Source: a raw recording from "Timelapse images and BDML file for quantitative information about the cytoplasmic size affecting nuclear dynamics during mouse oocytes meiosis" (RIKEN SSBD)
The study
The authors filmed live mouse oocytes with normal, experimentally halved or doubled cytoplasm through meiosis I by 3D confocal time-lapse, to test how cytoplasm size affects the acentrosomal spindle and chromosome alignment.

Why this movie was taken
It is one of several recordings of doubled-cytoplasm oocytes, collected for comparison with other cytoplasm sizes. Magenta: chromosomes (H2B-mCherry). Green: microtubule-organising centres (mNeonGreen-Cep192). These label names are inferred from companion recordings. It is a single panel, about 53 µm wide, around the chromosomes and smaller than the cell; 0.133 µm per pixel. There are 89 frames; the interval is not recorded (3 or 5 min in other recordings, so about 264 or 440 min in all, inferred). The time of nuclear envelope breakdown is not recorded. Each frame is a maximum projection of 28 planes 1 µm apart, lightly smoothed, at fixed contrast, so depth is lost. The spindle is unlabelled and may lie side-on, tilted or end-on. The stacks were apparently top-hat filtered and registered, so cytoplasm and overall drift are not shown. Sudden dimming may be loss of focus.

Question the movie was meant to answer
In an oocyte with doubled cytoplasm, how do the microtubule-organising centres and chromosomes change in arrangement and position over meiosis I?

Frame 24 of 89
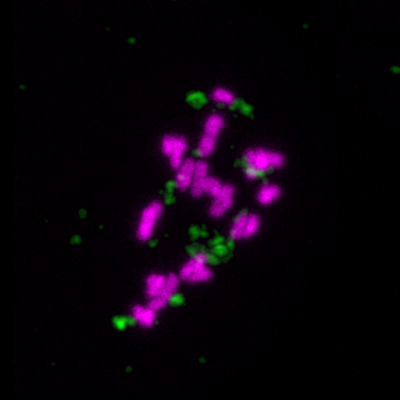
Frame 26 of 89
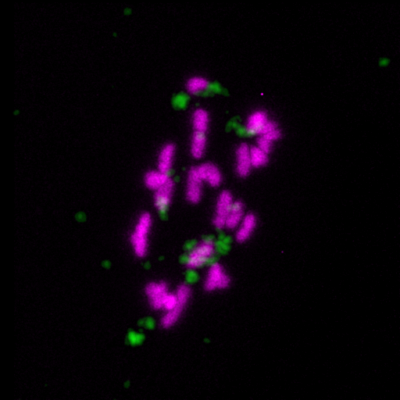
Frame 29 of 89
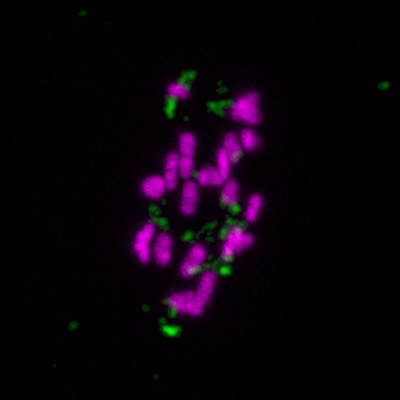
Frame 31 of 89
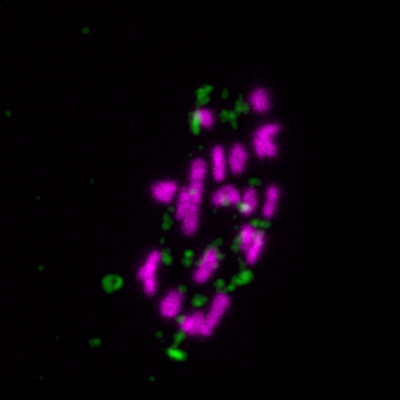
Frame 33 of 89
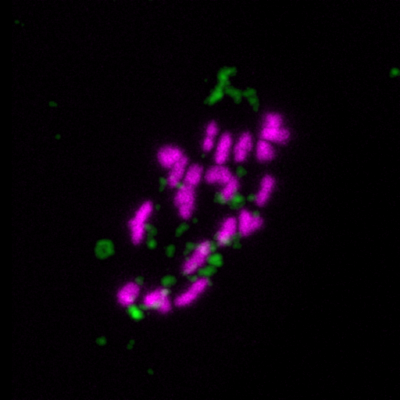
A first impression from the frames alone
Three times, a bivalent moves toward the upper pole beside a small MTOC, then later returns. Seen: (a) frames 21-33, a small bivalent reaches the upper cap with a detached Cep192 strand, then withdraws; (b) frames 38-46, a rod moves out toward the upper cap with small foci beside it, then rejoins the group; (c) frames 66-78, a focus overlapping a right-flank bivalent accompanies it toward the upper pole, after which the focus goes on to the pole and the bivalent falls back into the belt. The notes treat these separately. Inference: an off-pole MTOC sorting poleward may transiently drag or capture a bivalent until the link fails or attachment is corrected. The repetition makes chance overlap less likely, but only three cases are visible.

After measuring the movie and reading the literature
Chromosomes beside pole-bound spindle bodies; dragging unproven
In one mouse oocyte three chromosome pairs were seen near small spindle-organising bodies, but only one of the three clearly moved along with such a body, and in a sister oocyte one chromosome pair made a trip of similar size with no small body seen nearby.

The tests that would decide the question were not run: randomised pairing, a census of excursions, and depth. What follows concerns three events in one oocyte and one comparison bivalent in another.

In mouse meiosis I, acentriolar MTOCs are sorted to two poles while bivalents gather at the equator. The first reader saw three bivalents go toward the upper pole beside a small MTOC and return, and proposed that moving MTOCs drag them.

Shared poleward movement is clear in one of the three. In event (a), frames 21-33, a small bivalent and a Cep192 strand approach the upper cap together; their separation falls from 4.4 to 2.0 µm, and the strand overtakes. The bivalent falls back by about 4 µm as strand and cap appear to merge, although the array turns at that time. In (b), frames 38-46, the rod is already out at frame 39 and the tracked focus comes up behind it; a fainter earlier dot cannot be followed. In (c), frames 66-78, focus and flank bivalent advance together from frame 71 to 73 (2.9 and 1.4 µm), then the focus goes on to the pole. The flank protrudes 2.0 µm beyond the rest of the plate at frame 73, but it was already far out at frame 71 and is still so at 76-77.

Repetition of adjacency is weak evidence: at frames 20-49, 72% of chromosome objects lie within 1 µm of MTOC signal in projection. That is an edge distance to all MTOC signal, and does not test shared motion. Maximum projection could by itself have produced the adjacency; it is less able to produce the parting in (c), where pole separation is steady.

In sister oocyte L10, one bivalent goes from 4.4 to 9.0 µm off centre and back to 6.4 (frames 37-43), with no small focus within 5 µm. So a small off-pole MTOC is not always needed, though tilt may contribute. Against my reading, a focus touches another L10 rod on its return, and an L10 bivalent on a polar MTOC and a control still show similar pairs.

The best account, at about 60%, is MTOC sorting and prometaphase bivalent movement sharing a half-spindle. Carrying by an MTOC in at least one event stays at about 25%. The nearest paper opened, PMC12457643, uses the same probes and treats both processes, without pairing them in the passages read. The source paper could not be opened. Dragging is not supported as a shown mechanism; it is not refuted.

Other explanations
1. A moving MTOC transiently carries a bivalent in at least one event (about 25%). For: (a), and frames 71-73 of (c). Against: the strand overtakes the bivalent in (a); the tracked focus follows in (b); one L10 excursion had no small focus. That last shows foci are not always needed, not that they never pull. Not excluded.
2. Projection and tilt as the whole explanation (about 10%). For: depth is lost and the array turns between side-on and end-on over frames 31-66, including the return in (a). Against: in (c) pole separation is steady at 30-33 µm from frame 67 while the focus leaves the bivalent.
3. The bivalent brings the focus, or both are moved by shared microtubules (remaining about 5% as a separate account; hardly separable from 1). Order is mixed: bivalent ahead at first in (a), rod ahead in (b), focus passing in (c).

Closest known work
Nearest opened: PMC12457643 (passages). Same: mNeonGreen-CEP192 and H2B-mCherry in mouse oocytes; MTOC enrichment at poles; text on chromosome oscillation and polar ejection force. Differs: Kif11 dosage; no single MTOC paired with a single bivalent in the passages read. Left as new: one described case (a) of a bivalent and an MTOC strand approaching a pole together, mechanism unknown.
PMC4501430 (opened, passages): MTOC fragmentation and regrouping; slow correction of attachments cited.
PMC5797964 (opened, passages): aMTOC sorting and clustering; fast bipolarisation by HSET misaligns chromosomes; spindle level.
PMC7253481 (opened, MTOC passages): kinetochores needed for bipolarisation.
PMC6063951 (opened, passages): Cep192 asymmetry between poles.
PMC6168266 (opened, but the keyword search returned only references; abstract): fragmented aMTOCs and breakage of fragilised bivalents.
Kitajima 2011: seen only as a citation.

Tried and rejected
Repetition of adjacency as evidence of coupling: rejected for (a) and (b). Tracked focus as leader in (b) from frame 39: rejected. Dimming or repeated frames: rejected. An effect of doubled cytoplasm: not testable (control has 17 frames, no rates). My first draft called (c) modest against the plate edge; a check shows 2.0 µm of protrusion at frame 73, so that is withdrawn. The L10 right rod (tip 8.9 µm, frames 41-42) is not counted as focus-free, because green, apparently the pole, is 2.0-2.2 µm away. Automatic segmentation merges plate chromosomes (4-12 objects instead of about 20).

